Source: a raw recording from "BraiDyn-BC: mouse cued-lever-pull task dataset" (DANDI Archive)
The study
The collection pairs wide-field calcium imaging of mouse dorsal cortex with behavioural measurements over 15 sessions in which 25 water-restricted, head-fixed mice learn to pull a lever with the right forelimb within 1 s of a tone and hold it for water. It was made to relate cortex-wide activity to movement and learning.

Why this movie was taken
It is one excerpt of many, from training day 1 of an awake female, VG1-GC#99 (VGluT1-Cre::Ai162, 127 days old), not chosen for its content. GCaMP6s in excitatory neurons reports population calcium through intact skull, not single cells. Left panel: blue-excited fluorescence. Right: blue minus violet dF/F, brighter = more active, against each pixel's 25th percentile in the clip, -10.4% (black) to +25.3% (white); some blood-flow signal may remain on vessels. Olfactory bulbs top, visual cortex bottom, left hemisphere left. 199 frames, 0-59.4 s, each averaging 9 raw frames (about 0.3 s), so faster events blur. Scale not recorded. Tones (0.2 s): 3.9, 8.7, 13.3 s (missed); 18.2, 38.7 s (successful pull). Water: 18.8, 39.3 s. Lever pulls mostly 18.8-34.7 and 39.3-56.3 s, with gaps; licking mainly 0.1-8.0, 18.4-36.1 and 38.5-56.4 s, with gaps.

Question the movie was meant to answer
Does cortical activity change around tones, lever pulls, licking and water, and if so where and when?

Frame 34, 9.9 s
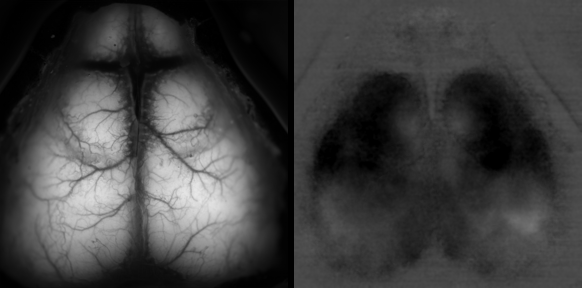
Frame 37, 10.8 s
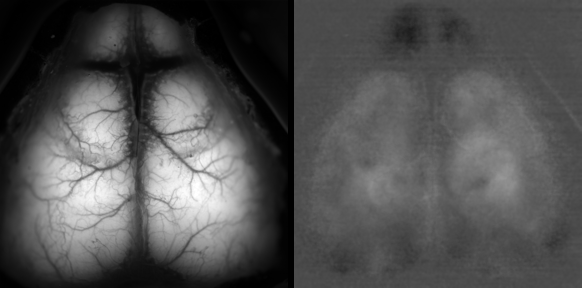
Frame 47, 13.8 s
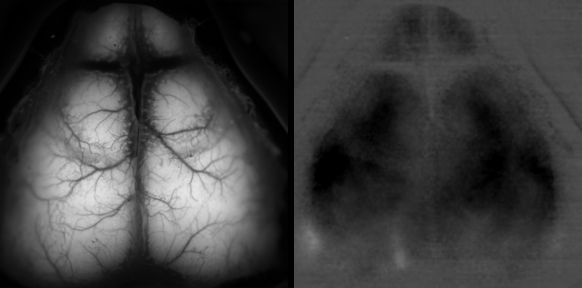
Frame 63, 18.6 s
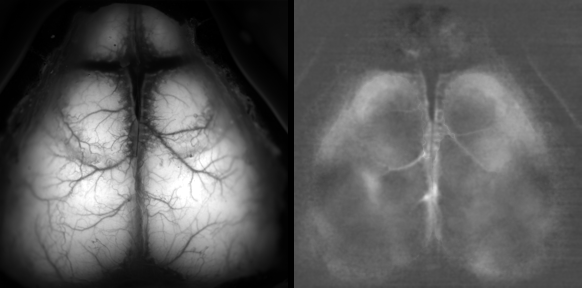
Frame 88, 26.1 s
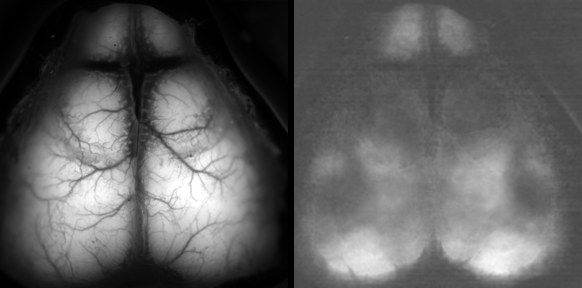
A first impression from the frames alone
One pair of medial frontal modules appears to reverse its relation to the surrounding cortex: spared or active in troughs, quiet islands during licking and movement. At 9.9, 15.0 and 59.4 s two compact medial frontal spots stand above deeply suppressed limb and face cortex. At 39.6, 40.5, 47.4 and 52.5 s, and partly at 18.6 s, quiet ovals lie at about the same places inside an active frontal arc. The notes treat the spots and the quiet islands separately. By eye they overlap, which suggests one territory (probably medial secondary motor or whisker motor cortex) in opposition to the mouth/limb network. Barrel cortex behaves similarly: active with frontal cortex in the 14.4 s burst and quiet during licking. Two competing modes, whisker/internal versus orofacial/limb, would fit, but the area identities are inferred. Dense midline veins and haemodynamic over- or under-correction are alternatives.

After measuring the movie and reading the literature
Medial frontal spots mostly swing less, not opposite
In one mouse, two small patches near the midline of the frontal cortex look bright when the cortex is quiet and dark when the mouse licks, largely because they rise and fall with their neighbours by a smaller amount, although a modest extra drop during licking remains in this clip.

Three tests the claim needs come first. A raw violet recording and whisker or face video are not available, so cause and area identity are untested. Tests against licking split: the result depends on the comparison region.

The observation holds. The bright spots of the quiet moments and the dark islands of licking are the same paired patches: centroids agree within about 3 pixels, overlap is six times chance. With the ROI drawn from early frames, the patch is above its local ring in 7 of 7 troughs (6 independent of the drawing) and below it in 9 of 9 peaks. Such a sign change is common, 49 of 150 random pairs, but none is as strong. Blue fluorescence alone shows it. Display scaling, baseline and averaging cannot produce a reduced swing; plain subtraction enlarges the contrast without creating it. The clip is one minute of one session.

The interpretation, a reversal between two modes, is not established. The patch rises and falls with every region measured. It swings 0.72 as far as its ring and 0.65 as far as the arc, and an area that follows its neighbours by less must look spared in troughs and quiet in peaks. Gain alone reproduces about three quarters of the island contrast and two thirds of the plain-trough contrast.

Gain is not everything. With the ring regressed out, the patch is lower during licking (-0.40) and load (-0.32); the licking effect survives removing bursts or limb cortex (-0.32). With the arc regressed out it vanishes. This residual leaves room for the reader's idea. Against it, the raw patch rises with licking, and of four other movies with enough licking only one, with few licks, shows a similar residual.

Two bursts, at 14.4-14.8 and 58.8 s, come when no licking is recorded and limb cortex is low. They are not private to the patch: barrel, mouth and arc join, and in the second the arc rises more. The claimed 15.0 and 59.4 s frames follow these bursts.

Repeatability is limited. In the same mouse the swing is nearly full on two other days (0.95, 1.00), so low gain is a feature of this clip, not a fixed property of the area. Relative sparing when limb cortex is low, and quieting when it is high, appears in all 3 movies of this mouse and clearly in 0 of 3 other mice, where ROI placement is approximate. Barrel coupling after global regression follows the same split, but disappears in two of those three after ring regression.

The nearest paper opened, PMC4909937, already reports barrel-motor co-activity in wide-field maps; the data paper reports an early return of secondary motor cortex to baseline. What is left as new is a strong contrast in one mouse.

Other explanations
(a) A licking/movement-linked mode opposing MF to mouth/limb cortex (about 25%). For: the ring residuals with licking and load above; MF|G with lick -0.23 (p 0.04) and load -0.35 (p<0.01); MF-arc with lick -0.33 (p 0.01); MF|ring with limb|ring -0.62, or -0.40 without bursts. Against: raw MF rises with licking (+0.26) and load (+0.33); raw MF-limb is +0.55, +0.71 without bursts; regressing out a signal that contains limb favours negative values; MF|arc with lick -0.04 here and positive in the resting movie of this mouse (+0.38) and other2 (+0.44); licking residual absent or weak in 3 of 4 other movies. (b) Haemodynamic over-correction or veins (about 6%). For: corrected contrast is larger than blue-only (SD 3.2 vs 2.6). Against: blue-only shows it, violet does not, vessel exclusion keeps it. (c) Percentile baseline, 0.3 s averaging or dim-pixel damping (about 4%): an offset cannot change an SD ratio; damping would weaken the dim arc, not brighter MF. A violet test on raw 16-bit data and whisker/face video are needed and could not be run.

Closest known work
PMC4909937 (opened), the nearest: mouse wide-field GCaMP; barrel seeds give remote co-active islands in motor cortex after global signal regression; drinking activates medial and lateral anterior motor cortex. Left as new: only the strong trough/peak contrast of one medial pair in one mouse. PMC8285666 (opened): whisker areas and frontal cortex excited while orofacial cortex is suppressed, but after a whisker stimulus in trained mice. PMC6859494 (opened): whisker M1 1.3-1.4 mm and tongue-jaw M1 2.4-2.6 mm lateral; same medial/lateral ordering as MF and arc, no spontaneous troughs. PMC12307678 (opened): MOs returns to baseline sooner after reward.

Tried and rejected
Withdrawn from my first draft: that no licking or load relation remains (true for the arc, false for the ring); the bootstrap intervals, which I had misread; and that the two bursts are specific to MF and barrel. From 14.0 to 14.8 s MF rises 14.7%, barrel 15.1, ring 11.1, mouth 10.3, arc 9.8, limb 3.7; from 58.4 to 59.0 s the arc rises more (17.1) than MF (11.0) or barrel (9.0). So these are broad frontal/whisker/face events sparing limb, 2 events. After ring regression, right barrel is the best remote partner only in the main clip (r 0.73); in the same mouse's other two movies anterior medial pixels win and barrel is about 0 (0.01, -0.05). Bursts do not create the low gain: without them SD ratios are 0.72 and 0.63. Day-7 rewards (6): MF peaks with the arc (13.9 vs 14.0%) and falls sooner. Low gain as a stable property of the area is rejected: SD ratios 0.95 and 1.00 in the same mouse on other days.

